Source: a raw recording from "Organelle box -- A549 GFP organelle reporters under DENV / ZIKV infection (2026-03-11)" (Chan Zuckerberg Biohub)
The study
Live human A549 lung adenocarcinoma cells, each well carrying one GFP-tagged organelle marker, were imaged in 3D every 6 h on a spinning-disk confocal in two uninfected wells, one Dengue-virus well and one Zika-virus well.

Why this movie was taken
It is one of 18 uninfected control fields for this marker (wells A1 and B1; this one is B1), for comparison with nine Dengue and nine Zika fields. It was not chosen for what it shows and may be uneventful. Left: GFP-tagged MAP1LC3B, a marker for autophagosomes, as a maximum projection that may not span the cells' whole depth; gamma 0.7, fixed contrast, brightest parts can saturate. Right: label-free phase of the same field, one plane. There is no nuclear, membrane or infection channel. Scale 0.353 µm per pixel. Only 4 frames, at 0, 6, 12 and 18 h after the first; cells can move, divide or detach unseen between them. Bleaching, drift and focus are uncorrected. Fields of one well may overlap and are not independent replicates.

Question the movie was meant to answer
In uninfected cells, how do the GFP-MAP1LC3B signal, its distribution within cells, and the cells' number, shape and position compare across the four time points, if they change at all?

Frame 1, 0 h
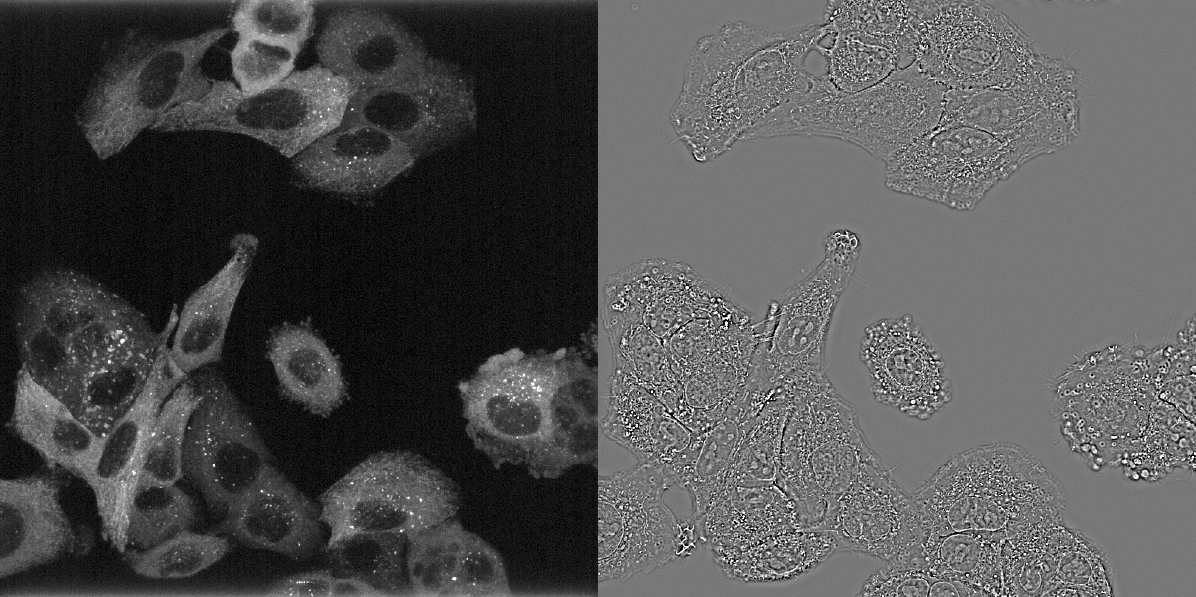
These A549 lung carcinoma cells are running basal autophagy, the housekeeping pathway that encloses cytoplasm in autophagosomes and delivers it to lysosomes. LC3B normally exists as a soluble cytosolic pool and a lipid-anchored form on autophagosome membranes, so diffuse GFP-MAP1LC3B mostly reports the first and puncta suggest the second. Puncta number reflects formation balanced against lysosomal clearance, so a snapshot cannot give flux; some puncta could also be protein aggregates or LC3 on other membranes. These uninfected cells set the baseline against which Dengue and Zika effects can be judged.

At the start, most of the tag is cytosolic and largely excluded from nuclei, with a few to dozens of puncta per cell. The cells differ widely: in the left-hand island, one dim cell carries many large, partly clustered puncta beside its nucleus, while brighter spindle-shaped neighbours have few. The spindle cells' cytoplasm is finely streaked along their length, possibly because LC3 associates with microtubules. Differences in overall brightness probably reflect expression and cell thickness as much as autophagy.

The cells form spread, subconfluent islands over a little under half the field, with open space for migration and division. A compact, equally bright pair pressed together in the upper island could be sisters from a recent division. A lone cell and one at the right-hand edge have knobbly, bleb-like margins, which could mean stress, incomplete spreading or edge retraction; one frame cannot decide.

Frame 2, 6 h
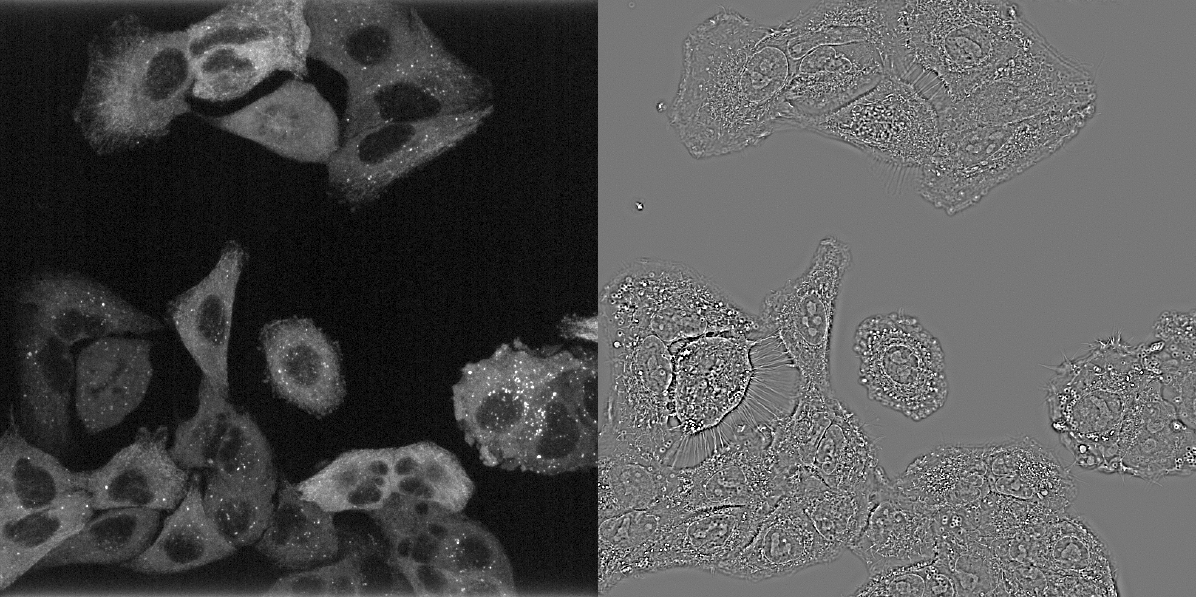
The culture is proliferating: two cells, one in the left-hand island and one in the upper island, are probably in mitosis. Both have become compact, hold on by retraction fibres in phase, and have lost their dark nucleus as GFP-MAP1LC3B fills the cell evenly, as expected when the nuclear envelope breaks down. The dark irregular bars in the left one are probably condensed chromosomes. In the lower island a third division has probably just finished: where a flatter, dimmer cell had one oval nucleus, there are now two groups of small, lobed nuclei with a faint seam between them, so probably two daughters with divided or lobed nuclei.

The large perinuclear puncta of the left island are gone; the compact cell there has only small, scattered ones. If it is the same cell, mitosis could explain this, since LC3 puncta are known to become fewer in mitotic cells (PMC5129964) and new autophagosome formation is reported to stop at mitotic entry (PMC7138195), but its identity is uncertain after 6 h.

The right-hand-edge cells have gone the other way. Their puncta have multiplied and gathered between two neighbouring nuclei while their diffuse pool is no weaker, so more LC3 is on membranes or in aggregates there, through more formation or slower clearance. There is therefore no uniform shift.

The lone cell stays attached and knobbly, so its blebby margin is not a quickly fatal state. The spindle cells have rearranged, some becoming more polygonal.

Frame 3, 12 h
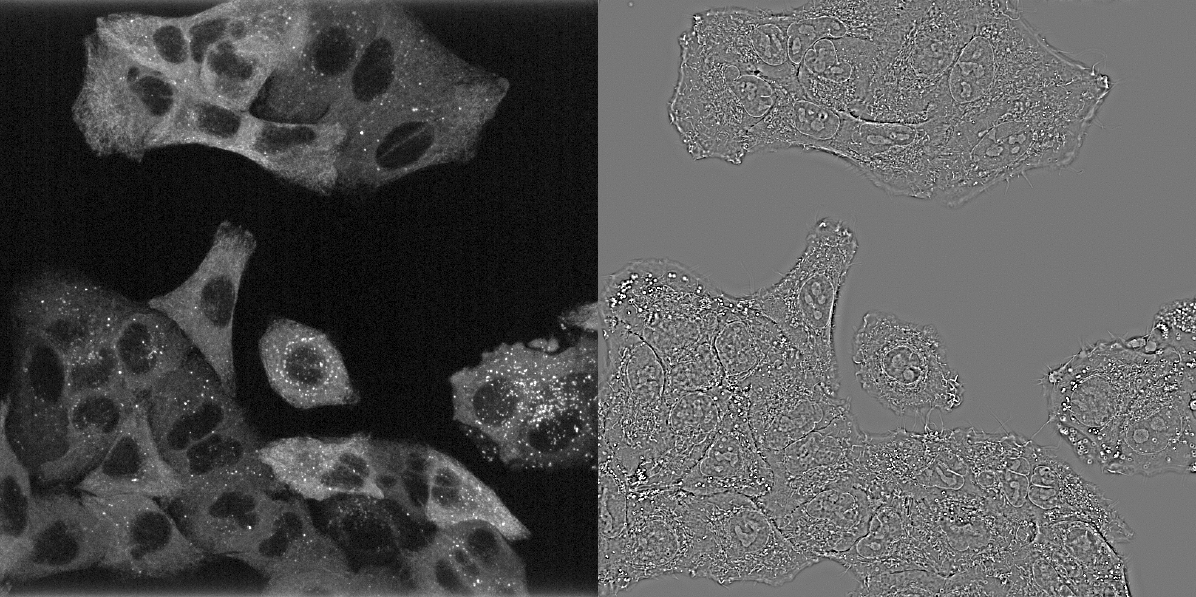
The culture keeps proliferating and spreading, now covering about half the field, and both probable mitoses seem to have finished. In the upper island, two flattened cells with dark, LC3-excluding nuclei and clear nucleoli lie where the compact cell was, probably its daughters. In the left island, the compact cell and its retraction fibres are gone, and spread cells with intact nuclei close the gap.

The bright pair in the lower island has moved apart, with a dimmer cell now between them. Each still has a divided or lobed nucleus, so this is less likely a passing stage of nuclear reassembly than lasting nuclear abnormality, perhaps from faulty chromosome segregation. Both also show more small puncta. Several dimmer neighbours in the left and lower islands now have lobed or notched nuclei too.

The lone cell has lost most of its blebs, become angular and gained a ring of perinuclear puncta. LC3-positive vesicles probably gather there with lysosomes, but more formation or slower clearance could each explain the rise. At the right-hand edge puncta have increased again: spots now hold roughly a fifth of the LC3 signal, up from about an eighth at 6 h, and crowd between the nuclei. Many other cells still have few, so the differences remain cell by cell.

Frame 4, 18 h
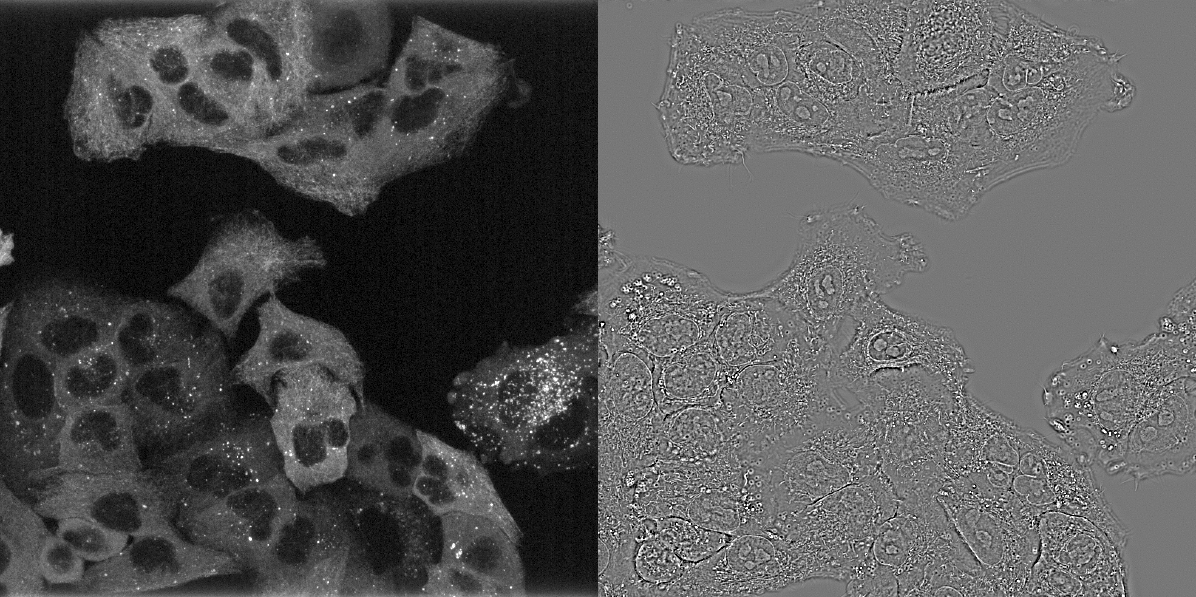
The culture is closing its gaps by spreading and migration while autophagy stays uneven from cell to cell. The lower island has probably reached the lone cell: a spread, angular cell of similar brightness, with similar paired nucleoli, lies almost where it was and now touches both the former spindle cell and one bright daughter. If it is the same cell, its nucleus has shifted only about 9 µm, so contact came from its own spreading and from the neighbours' approach. Its perinuclear ring of puncta has mostly gone, so that rise was transient, through clearance or less formation. The former spindle cell has fanned a broad, streaked margin into open space, probably a leading edge.

Both bright daughters still have paired or lobed nuclei, supporting lasting nuclear abnormality, and their wider separation shows they remain motile. By eye, roughly a third of the cells now have lobed or paired nuclei. Two small, compact neighbours in the lower-left island may be recent daughters. A rounded, dim cell in the upper island, its nucleus now poorly defined, could be entering mitosis or simply be thick. A very bright cell is entering past the left border.

At the right-hand edge, LC3 has shifted further from cytosol to puncta. Spots, now packed beside and between the nuclei, hold about a quarter of the signal, and the diffuse pool has dimmed while overall brightness fell only slightly. Strong recruitment to membranes, lagging clearance or aggregation could each do this. The rest of the field shows no such trend over 18 h.

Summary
Autophagosomes enclose cytoplasm and deliver it to lysosomes. Diffuse GFP-MAP1LC3B mainly reports the cytosolic reserve, while puncta suggest LC3 on membranes, balanced between formation and clearance. At 0 h most cells held a largely cytosolic tag with few to dozens of puncta; a dim left-island cell had large perinuclear clusters. At 6 h those clusters were gone, two compact cells without clear nuclei were probably in mitosis, and a lower-island cell had probably become two bright daughters with lobed nuclei. By 12 h spread cells with nuclei occupied both mitotic sites, suggesting division had finished. The lone cell had lost most of its blebs and gained perinuclear puncta. By 18 h a similar cell with fewer puncta, almost in the same place, was in contact with the lower island, and the former spindle cell had fanned out a broad margin. The right-hand-edge cells changed steadily throughout: puncta multiplied and crowded between their nuclei, and the diffuse pool had dimmed by 18 h. The system combined growth and migration with autophagy that varied between cells.

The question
The movie answers largely. Across the field there is no shared rise or fall: puncta per cell area stay within about 15% (roughly 41 to 48 per 1000 µm² at one fixed detection threshold), median brightness is nearly flat, and the tag stays mostly cytosolic and weak in nuclei. The exceptions are local: loss of left-island clusters (0 to 6 h), the lone cell's ring (12 h), and the right-hand-edge cells, where the share of signal in spots climbs from about 10 to 13, 19 and 24%. Cell number rises modestly, by eye from about 29 to 36, through probable division and some entry from outside. Covered area grows from 43 to 45, 52 and 57%, mainly after 6 h. Without a nuclear marker, counts are approximate, and 6 h intervals make identities uncertain. Puncta cannot give flux.

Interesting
1. The bright pair has paired or lobed nuclei from 6 to 18 h, and such nuclei become commoner here, by eye from a few cells at 0 h to roughly a third at 18 h. Other uninfected fields also contain them, some already at 0 h, so they need not be a response to anything in this well. Faulty chromosome segregation, binucleation or simply folded nuclei are possible. I am fairly confident of the shape, less of its origin. Frequent imaging with histone and lamina markers would distinguish these.

2. The right-hand-edge cells move LC3 from cytosol to puncta over 18 h while their knobbly margin becomes smoother. Slow lysosomal clearance or chronic stress could cause the build-up, but aggregates or LC3 on damaged lysosomes are possible. The rise is clear, its cause uncertain, and neighbouring cells overlap. Some other uninfected cells are equally puncta-rich, so infection readings need many control cells. Bafilomycin, a tandem mCherry-GFP-LC3 reporter, and p62 and galectin-3 staining would test it.

3. The lone cell swaps blebs for an angular, spread shape as perinuclear puncta peak at 12 h. Changed adhesion might alter autophagy, or the timing may be coincidence. Confidence is low: one cell, and its identity at 18 h, though supported by its position and paired nucleoli, is only probable. Five-minute imaging with lysosome and actin markers, on substrates of differing adhesiveness, would test it.

